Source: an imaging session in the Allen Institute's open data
# In a still mouse, the inhibitory cells of visual cortex echo each image

Flash a familiar picture at a running mouse, and the inhibitory neurons of its primary visual cortex answer with one smooth wave. In the session described here, the same cells did something else when the mouse sat still. They responded weakly to the picture, peaked just after it vanished, dipped together, and then rose again 0.3 seconds after the screen had gone blank. Two thirds of them took part in this echo, or two fifths on the strictest count, and it appeared at every depth examined. With even slight movements of the running wheel, it was half the size.

The session also contained an accidental experiment. Seven minutes before the task ended, the mouse stopped working for water. It rested, ran for three and a half minutes, and rested again while the pictures kept coming. That stretch separates movement from work, and shows that running means different things to different inhibitory cells.

## The cells and the task

Cortical inhibition comes from several families of neurons. Parvalbumin cells restrain the cell bodies of excitatory neurons, and somatostatin cells restrain their dendrites. VIP cells mainly inhibit other inhibitory cells. Layer 1, just under the surface, holds neurogliaform cells and their relatives, which sit among long-range feedback and neuromodulatory axons.

In this four-month-old male mouse, the calcium indicator jGCaMP8s was targeted to all these families at once. Eight planes, each 400 µm square and lying 40 to 305 µm deep, yielded 471 usable cells from layer 1 through layer 2/3. Their molecular identities are not available here, so every assignment to a family below is a guess. Activity is given as ΔF/F, the percentage change in fluorescence from baseline. A cell's "response" is its rise from just before a flash to 0.16–0.37 s after onset.

The mouse was at the last stage of training on a change-detection task. One of eight familiar photographs appeared for 0.25 s every 0.75 s, and licking within 0.75 s of a switch to another photograph earned water. Licking too early postponed the switch. Five minutes of grey screen came before and after the hour-long task, and a repeated 30-second film closed the session.

The mouse was impatient and slow. It began a bout of licking about every four seconds, and its rewarded licks took a median of 0.57 s. Still, it was watching. After a pause of at least three seconds, it licked in time at 70% of changes and at 30% of repeats, though also at 9 of the task's 19 sham changes. In the 53 minutes that it worked, it caught 92 of 134 changes, and on 36 of the 42 misses it licked slightly too late.

## Stillness adds an echo

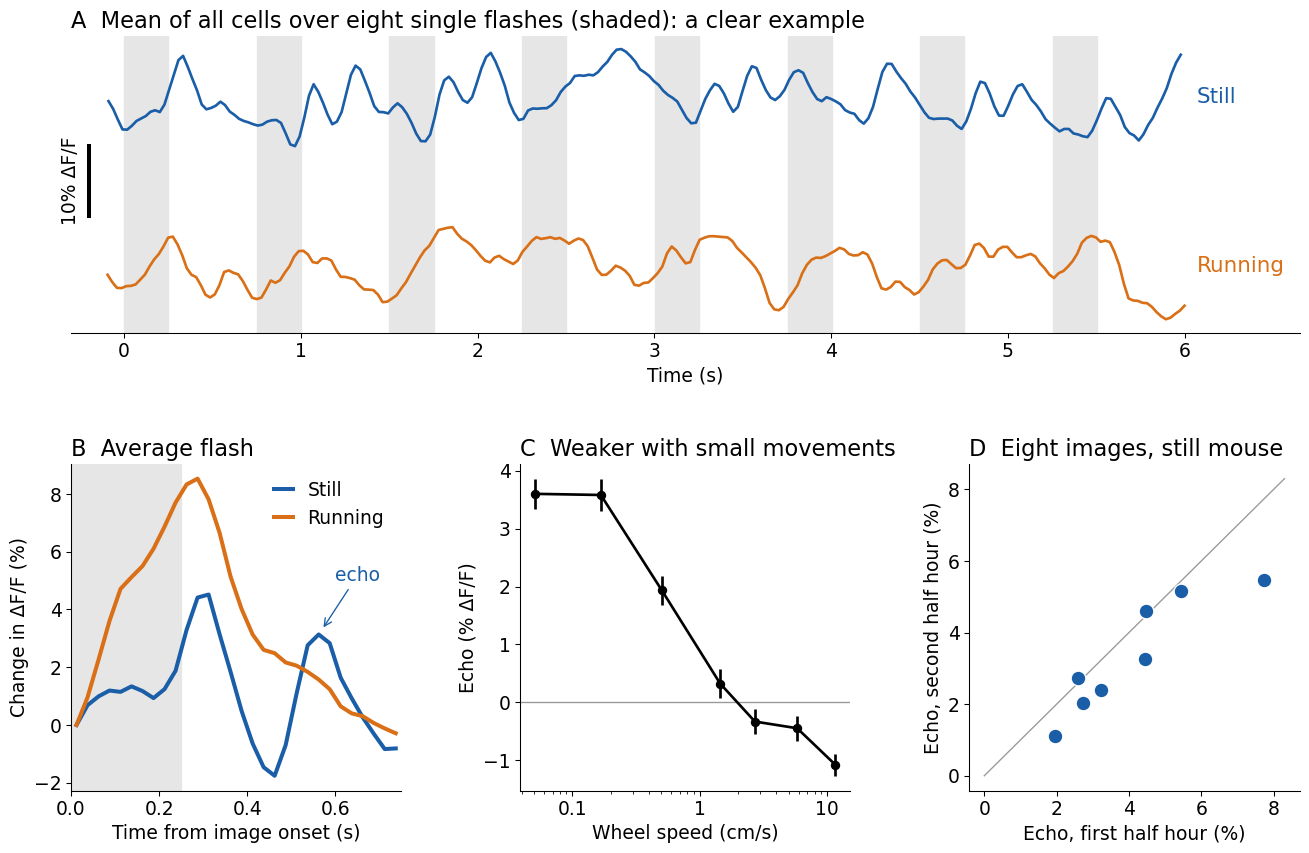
During running, the population rose to a single peak 0.28 s after image onset and then decayed (panels A and B). During stillness, the average response was a third as large, 2.6% against 7.5%, and it broke into beats. A small bump near 0.1 s was followed by a peak at 0.31 s, a trough at 0.46 s and a further peak at 0.56 s. The beats were about a quarter of a second apart, a rhythm near 4 Hz, and could often be seen on single flashes.

The echo, meaning the rise from that trough to the last peak, averaged 3.6% over 558 still flashes. It was significant in 67% of cells. Over 674 running flashes, the population instead fell by 0.9% in the same interval, and only 7% of cells rose. The transition was graded and began at very low speeds (panel C). At wheel speeds of just 0.3–1 cm/s the echo was down to 1.9%. It was absent during licking, which nearly always came with movement.

The echo was not a sign that the mouse had given up. It measured 3.6% in still moments while the animal was working and 3.6% after it quit. Strong echoes before a change were not followed by slower licks. Nor was stillness enough by itself. Fluctuations near 4 Hz were about eight times more powerful during rest with flashes than during rest with a grey screen, and four times more powerful than during running with flashes.

Brain movement is an unlikely cause, because the echo was largest when the animal moved least. It was not merely hidden under the larger running response, because the difference remained between flashes with responses of similar size. The neuropil, the mesh of inhibitory fibres around the cells, echoed about three quarters as strongly as the uncorrected cell bodies and probably inflates the count. Subtracting its whole signal, a harsh correction, still left the echo in 41% of cells and in 62% of the brightest quarter.

Other work shows that familiar stimuli evoke oscillations near 5 Hz in the membrane potential and firing of neurons in this area, along with a weaker initial response. Those oscillations have been linked to stronger connections within the cortex and weaker input from the thalamus (Gao and colleagues, 2021, Journal of Neuroscience). The echo may be the inhibitory side of that phenomenon: the network would fall briefly silent, rebound, and carry most of its interneurons along. The published oscillations are also larger in still mice, but they can stay strong during movement, whereas this echo disappeared.

The flash timing leaves an ambiguity. Each image lasted one 4 Hz cycle and each gap lasted two. The cells may have a natural rhythm that the task happens to fit, or they may simply answer the start and end of each image and then rebound once.

## Some pictures echo more than others

In the still mouse, the echo ranged from 1.5% for the least effective photograph to 5.8% for the most effective. The pattern across photographs was nearly the same in the two halves of the task, with a correlation of 0.92 (panel D above). Decaying calcium from a large response can mask an echo, but allowing for this still left a range of 1.9% to 5.2%.

Pictures that drew the weakest first response at rest left the largest echo, with a correlation of −0.81 across the eight. That link is partly built in, because each echo raises the baseline for the next response. A picture's response during running predicted its echo poorly, with a correlation of about −0.3. The time course did differ, however. With the three pictures that echoed most, activity was already dipping before the flash ended, while with the other five it held or kept climbing.

Individual cells told the pictures apart only weakly. Although 82% had a detectable preference, image identity explained just 1.3% of the flash-to-flash variation in a typical cell. Together, the cells identified the picture on 59% of still flashes and 73% of running flashes, judged on held-out trials where chance was 12.5%. The echoing state thus carried a poorer but still usable account of the image.

One guess is that some pictures hold this patch of cortex active throughout the flash, while others let it fall silent early and start to beat. The photographs were not available for analysis, so the responsible feature is unknown.

## Pictures drive the deep cells and suppress some upper ones

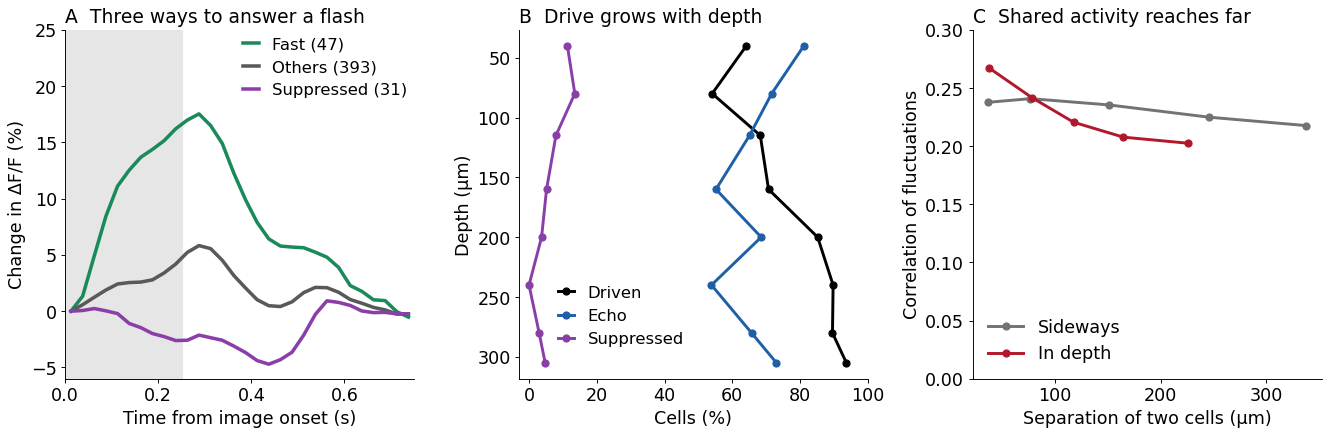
Repeated flashes drove 76% of all cells, but depth mattered (panel B). They drove 58% of the upper cells, at 40–80 µm, and 91% of the deep cells, at 240–305 µm in lower layer 2/3. The mean response grew from 1.9% to 6.8%. The gradient survived full subtraction of the neuropil, though the driven shares fell to 19% and 64%. The echo showed no such rise with depth, appearing in 54–81% of cells in each plane.

Two minorities stood out (panel A). The tenth of cells with the strongest early response began to rise about 50 ms after onset, and 45 of these 47 lay at 115 µm or deeper, compared with three quarters of all cells. These fast cells kept reporting the picture in either state. On held-out flashes they responded by 12% during stillness and 19% during running, while the remaining cells gave 1.8% and 6.4%. Their echo was little more than a shoulder. Their activity also followed running speed only loosely, with a median correlation of 0.12 against 0.45 for the rest.

At the other extreme, 31 cells were suppressed by the repeated picture and recovered in the gap. They made up 13% of upper cells and 3% of deep cells. Their echo, which includes this recovery, was 6.6%, nearly twice the population average. Their number is uncertain because the surrounding neuropil brightened while they dimmed: only 2 cells qualified without neuropil correction, and 113 did with the harshest one.

The depth gradient fits the known flow of visual input from layer 4 upward. The suppressed cells resemble VIP cells, which in this task are suppressed by familiar images and ramp up between them (Garrett and colleagues, 2020, eLife). The fast cells could be parvalbumin cells receiving strong feedforward input. They could also be somatostatin cells, whose responses in layer 4 grow with familiarity (Hayden and colleagues, 2021, Journal of Neuroscience).

## Shared fluctuations span the whole field

The cells rose and fell together even after the effects of image, running and licking were discounted. The remaining correlation between two cells averaged 0.24, and 89% of pairs were positively correlated. Sideways distance hardly mattered (panel C above). Pairs in different planes correlated at 0.24 when 20–50 µm apart and at 0.22 when more than 300 µm apart.

Depth mattered somewhat more. Correlation fell from 0.27 between neighbouring planes to 0.20 between planes at least 200 µm apart. Full neuropil subtraction lowered the average to 0.15 but kept this pattern. Even so, separation in depth explained only about 3% of the differences among pairs, and correlations within a single plane ranged from about −0.1 to 0.6. Widespread arousal signals, acting on intermingled cell types whose mixture shifts with depth, could produce such an arrangement.

## Upper cells fade during a long run

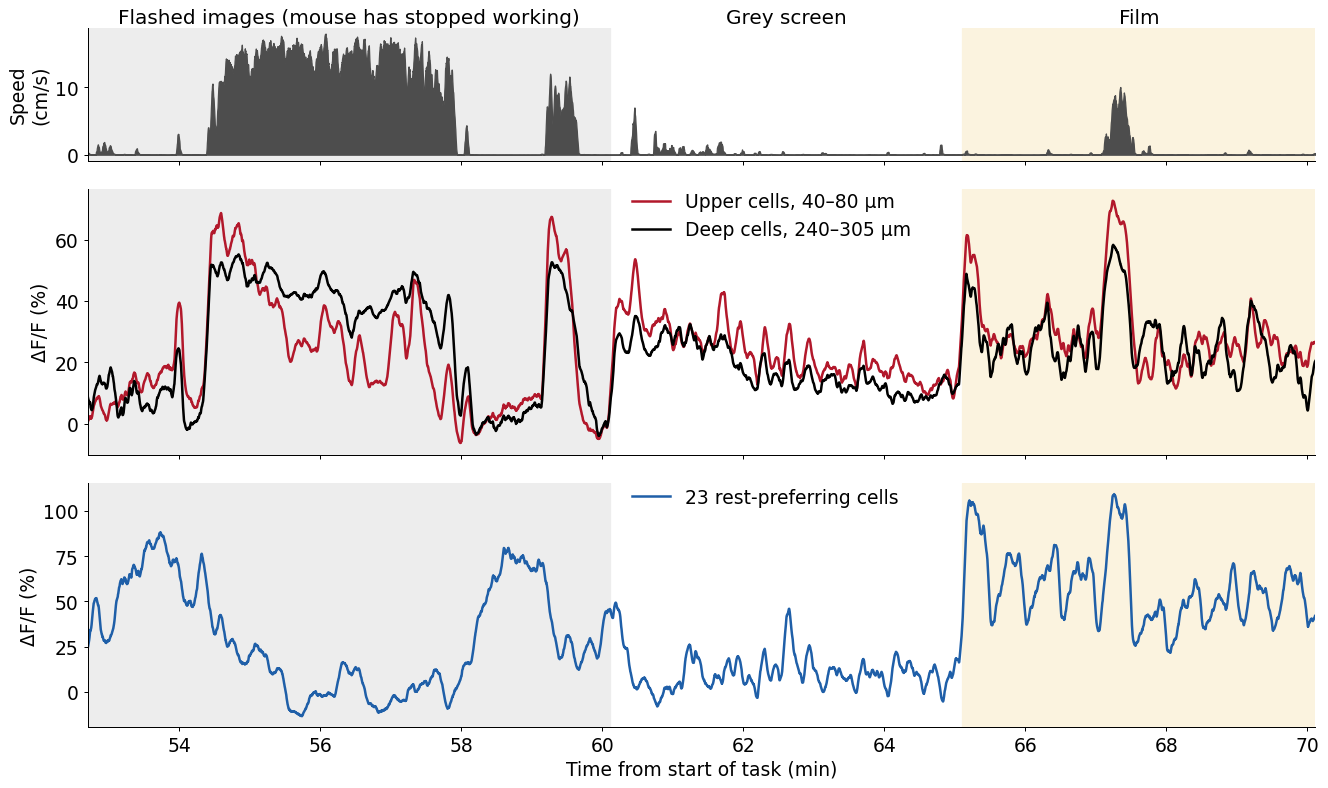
Running was a powerful influence. Across the task, 76% of cells became significantly more active with speed, and only 4% became less active. The long run near the end showed that this shared rise hides different time courses (middle trace).

In the first 40 seconds, upper cells rose 50 percentage points above their resting level and deep cells rose about 45. Some two minutes later the mouse was running slightly faster, 15 cm/s against 13. Yet upper cells had fallen to 13 points above rest, and deep cells only to 33. Among cells that rose clearly at the start, 74% of upper cells lost more than half their gain, compared with 30% of deep cells.

Bleaching or drifting focus cannot easily explain the fade. It was interrupted by brief surges, and it appeared in uncorrected fluorescence. A new, slower run after a minute's rest lifted the upper cells by 46 points again. However, this was the only long, steady run. Eight shorter and more ragged runs earlier in the task showed no consistent fade.

The upper cells may therefore report the arousal that accompanies setting off, while deeper cells follow continued locomotion. In other experiments, noradrenergic axons in cortex track brief pupil dilations, whereas cholinergic axons stay active during locomotion (Reimer and colleagues, 2016, Nature Communications). Different sensitivity to these two inputs is a plausible mechanism, but neither was measured here.

## A few cells prefer rest, but only during flashes

Twenty-three cells, 14 of them within 115 µm of the surface, ran against the majority. They were picked out because their activity fell with speed during the first 26 minutes of the task. In the last nine minutes, 21 of them did so again, with a median correlation of −0.58. Their activity averaged 69% in the rest before the long run, 0% in the body of the run, and 69% in the rest after it, a plateau they took about 40 seconds to reach (bottom trace above). While the mouse was still working and its pauses were brief, the contrast was smaller, 34% at rest against 15% running.

It would be natural to call them rest cells, but the remainder of the session contradicts that. With the mouse resting before a grey screen, they sat at only 11%, and running before the task raised them to 28%. During the film they averaged 49% at rest and 101% during the single bout of running. They climbed just as high when the film first came on and the mouse was motionless, so arousal may explain both peaks. Stillness favoured them only among flashing pictures, the same combination that produced the echo.

Their own echo was twice that of other cells, 7.1% against 3.4%. Their activity over 15-second stretches also tracked the size of the echo in the other cells, with a correlation of 0.67. That link fell to 0.46 after allowing for movement, and to 0.15 after also allowing for which picture was showing. They seem to share the echo's causes, but nothing here shows that they generate it.

Some interneuron subtypes, including certain parvalbumin cells and one subtype of Lamp5 cells, the family that includes neurogliaform cells, are most active in still, synchronised states. Subtypes with that preference also lock more tightly to cortical oscillations and tend to express inhibitory acetylcholine receptors (Bugeon and colleagues, 2022, Nature). These 23 cells may belong among them. Their behaviour during the film and grey screen suggests that the preference depends on the input as well as the cell. Repeated rebounds may excite them at rest, and running may quiet them by removing those rebounds.

## A change of picture recruits inhibition with or without a lick

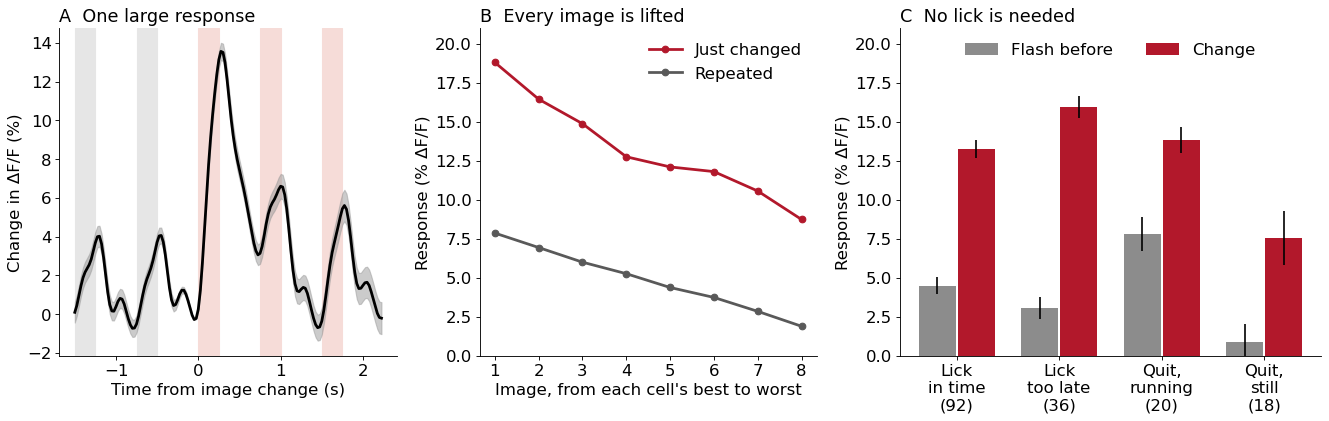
When the picture changed, the population response tripled, from 4.3% on the preceding flash to 13.2% (panel A). Of all cells, 68% responded significantly more and none significantly less. The difference began about 60 ms after onset, half a second before the typical lick. By the third showing, the response was back to 5.9%.

The increase applied to every picture (panel B). On average, a cell's least preferred picture, newly appeared, drew as much response as its favourite repeated: 8.7% against 7.8%. The population also identified the picture better, on 92% of changes compared with 67% of repeats.

A larger response did not mean a better-timed answer (panel C). Changes followed by a late, unrewarded lick evoked 15.9%, slightly more than the 13.3% on rewarded trials. After the mouse quit, changes still evoked 13.8% while it ran, against 7.8% for the preceding flash. It slowed down after 16 of those 20 changes, but after only about half of repeats, so it apparently still noticed them. When it had quit and sat still, changes evoked 7.5% against 0.9% for the preceding flash. The extra response to a change thus survived quitting in either state, at six to seven percentage points compared with nearly ten during work.

The early onset and the persistence without licking point to a sensory mechanism. Probably the excitatory inputs carrying the repeated picture adapt, a different picture arrives through fresh ones, and interneurons pool both. State or preparation to act may add to this, since repeats that drew a mistaken lick also evoked more than ignored repeats, 6.8% against 4.0%.

## What one session can support

These are observations from one patch of cortex in one mouse. No pupil or eye record was available, so arousal is inferred from the wheel and the tongue, and eye movements cannot be excluded. The focus drifted by 6–16 µm over the session, which makes comparisons across seconds safer than comparisons across the hour. No excitatory cells were recorded and no unfamiliar photographs were shown, so the echo's dependence on learning and its effect on the cortex's output remain untested.

The firmest result is that the timing of inhibitory activity, as well as its amount, depended on whether the mouse was moving. The same cells, shown the same pictures, produced one wave in a running mouse and a series of beats in a still one. Varying the length of the flash and the gap would show whether that rhythm belongs to the circuit or to the task.

